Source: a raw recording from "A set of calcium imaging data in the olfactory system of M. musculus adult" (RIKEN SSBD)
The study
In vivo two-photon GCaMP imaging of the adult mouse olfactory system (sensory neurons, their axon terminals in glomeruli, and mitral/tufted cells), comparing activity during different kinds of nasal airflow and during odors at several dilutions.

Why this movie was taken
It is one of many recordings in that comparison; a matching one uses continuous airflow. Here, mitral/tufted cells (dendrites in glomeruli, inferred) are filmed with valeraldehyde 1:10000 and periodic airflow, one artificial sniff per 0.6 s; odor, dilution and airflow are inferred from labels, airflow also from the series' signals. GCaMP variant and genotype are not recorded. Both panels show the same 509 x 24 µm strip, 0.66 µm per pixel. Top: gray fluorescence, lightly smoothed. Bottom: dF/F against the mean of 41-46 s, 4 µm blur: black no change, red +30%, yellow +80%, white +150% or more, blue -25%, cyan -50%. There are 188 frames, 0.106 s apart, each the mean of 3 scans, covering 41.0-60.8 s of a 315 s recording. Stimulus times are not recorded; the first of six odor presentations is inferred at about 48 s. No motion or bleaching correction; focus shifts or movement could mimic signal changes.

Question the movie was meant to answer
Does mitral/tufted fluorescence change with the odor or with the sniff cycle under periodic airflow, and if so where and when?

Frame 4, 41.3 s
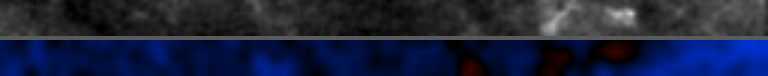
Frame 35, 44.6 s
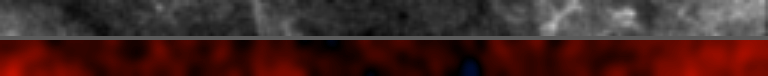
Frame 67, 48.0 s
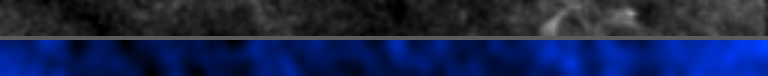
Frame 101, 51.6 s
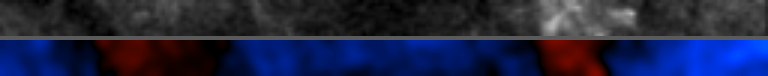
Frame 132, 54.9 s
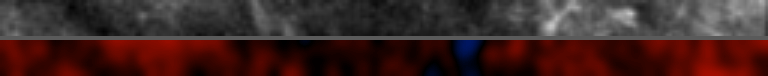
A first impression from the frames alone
Sharply bounded suppression of one neuropil domain during odor excitation elsewhere, ending abruptly without overshoot. Seen: the far neuropil has an ordinary crest near 48.3 s. It then stays below baseline for about two sniffs while distant domains are strongly excited. By 49.5 s the suppressed region has a fairly sharp edge just beyond the bright patches. The kymograph, which appears to sample this region, shows the deepest values near 49.1-49.3 and 49.6-49.8 s, after the excited domains crest near 48.7 and 49.4 s. The drop is somewhat deeper toward one long edge of the strip. Positive values return by 50.0 s, and the first crests look no larger than usual. Known: mitral/tufted suppression can come from interglomerular inhibition or from reduced glutamate input. Inference: a sharp edge suggests suppression organised by glomerulus, and the lag suggests it may follow the excitation. The tissue switches off the mean level while a weak sniff ripple survives, so this may be subtraction more than loss of sniff drive.

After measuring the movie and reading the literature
Odor halves sniff-driven signal in a non-excited patch
In one recording, while an odor lit up part of a mouse's olfactory bulb, the far end of the imaged strip dimmed for about two artificial sniffs and its sniff-by-sniff flicker fell by about half; a second recording, with steady airflow, showed no clear dimming.

Tests that are missing come first. The claim needs the other five presentations, clean-air valve switches, a calcium-independent fluorophore and glutamate imaging; none is available. The one other movie gives no clear repeat (0 of 1).

Under artificial sniffing the far end of the strip brightens and dims with every airflow pulse; a 0.60 s template describes 96.5% of its variance outside the odor period. During the one odor presentation, two of two crests are reduced, to -0.03 and -0.14 where crests before odor reach 0.11 to 0.20, while troughs deepen less. The mean falls by 0.165 and ripple gain falls to 0.52, outside all 138 overlapping baseline windows. The second sniff is suppressed more than the first. No rebound follows. The border is 24 µm wide, like an excited domain's edge. The described gradient toward one long edge is not present in row averages.

The first reader suggested subtraction with surviving sniff drive. Simulated offset-only suppression, with or without scattered light, never gave a gain as low as 0.52. Subtraction clipped at a floor fits nearly as well as gain plus offset, so a divisive mechanism is not shown. Allowing for scatter lowers gain in neighboring regions too (0.40-0.47), and columns 168-180 sit at their null minimum, so the gain loss may not be confined to the far domain; the negative mean is.

Under continuous airflow the dip is -0.04 against the pre-odor level but -0.025, inside the null, against both sides. A dip as large as the periodic one would have been detected there. Thus the dip is weaker under continuous flow in this pair of movies. Whether airflow is the cause is untested: a middle domain is excited less strongly, and the starting gray level is lower (0.214 against 0.266), so less could be lost.

Could processing produce this? Averaging three scans gives 5.65 frames per sniff, enough to follow it and identical before and during odor. The blur widens the border but cannot create a dip. Detector offset changes fractions, not ripple gain. The excerpt limits the result to the first presentation. Lateral motion is small; axial motion and a fall in texture correlation (0.92 to 0.83) leave a small doubt.

Suppressed glomeruli beside excited ones are known (PMC11908152), usually with reduced glutamate (PMC8059884). The likely source paper could not be read. What is seen is real suppression in one domain; cause, mechanism and generality are untested.

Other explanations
1. Subtraction with intact sniff drive. Simple form rejected. Subtraction clipped at a floor fits nearly as well as gain plus offset (RMS error 0.044 against 0.0395, both with two free parameters), so it is not excluded. About 35%.
2. Reduced receptor or sensory-neuron activity. PMC8059884 finds mitral/tufted suppression usually accompanied by reduced glutamate. Not testable here. About 50%.
3. Lateral inhibition from excited domains. Timing fits. Against: the brightest domain is also saturated in the continuous movie without a clear dip; not decisive, because domain B is weaker there. About 45%; not exclusive of 1 or 2.
4. Global change in sniff modulation. For: scatter-corrected gain is also low in two neighboring regions. Against: it does not explain the localized negative mean. About 20% as a contributor.
5. Detector undershoot. Columns nearer the bright domain are not depressed, the dip does not follow its row profile, and similar brightness in the continuous movie gives no clear dip. About 2%.
6. Focus or motion. Lateral shift averages 0.12 sampled pixels or less (about 0.24 µm). Far-texture correlation falls from 0.92 to 0.83 during odor, which could be lower signal or a small axial shift; axial motion is not excluded. About 5%.
7. Phase shift of the ripple. Crests stay within about a frame of the expected times.

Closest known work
Nearest: PMC8059884 (passages opened), glutamate and calcium imaging in mitral/tufted glomeruli. Same: odor suppression below baseline within a glomerulus (suppressive calcium responses in 1.8% of glomerulus-odor pairs in anesthetized and 21% in awake mice), nearly always with reduced glutamate. Different: no clean-airflow ripple gain and no periodic against continuous flow in the passages read.
PMC11908152 (passages opened): excited and suppressed mitral/tufted glomeruli in one field over concentrations. Same spatial pattern; no ripple-gain analysis in the passages read.
PMC6597857 (passages opened): artificial inhalation; suppression of mitral and tufted cells, with detection dependent on baseline activity. That dependence could itself explain a weaker dip under continuous flow. Cells, not domains.
PMC13116878 (passages opened): cites Iwata 2017 for airflow-responsive mitral dendrites in 80% of glomeruli.
PMC7335155 (passages opened): antagonism in odor mixtures; different stimulus.
PMC7378796 and PMC3610170 (passages opened): sniff-locking, not this effect.
Left as new: only the measured halving of ripple gain in one suppressed domain, and its weakness under continuous flow, each from one presentation; the source paper may already contain them.

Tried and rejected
Detector undershoot; lateral motion; a steady gradient toward one long edge; rebound; pure offset with or without scatter (simulated); lag as evidence of cause (odor-evoked crests come about a frame earlier in the sniff cycle than clean-air crests, so a missing crest alone could give a one-frame lag); a clear repeat under continuous airflow. Not usable: gain in the bright patches (columns 182-205: 0.33, null SD 0.35, spontaneous flashes) and in the gap at 151-161 (null SD 0.24). Columns 168-180 gave 0.68, at the null minimum, which counts mildly against a gain loss confined to the far domain.

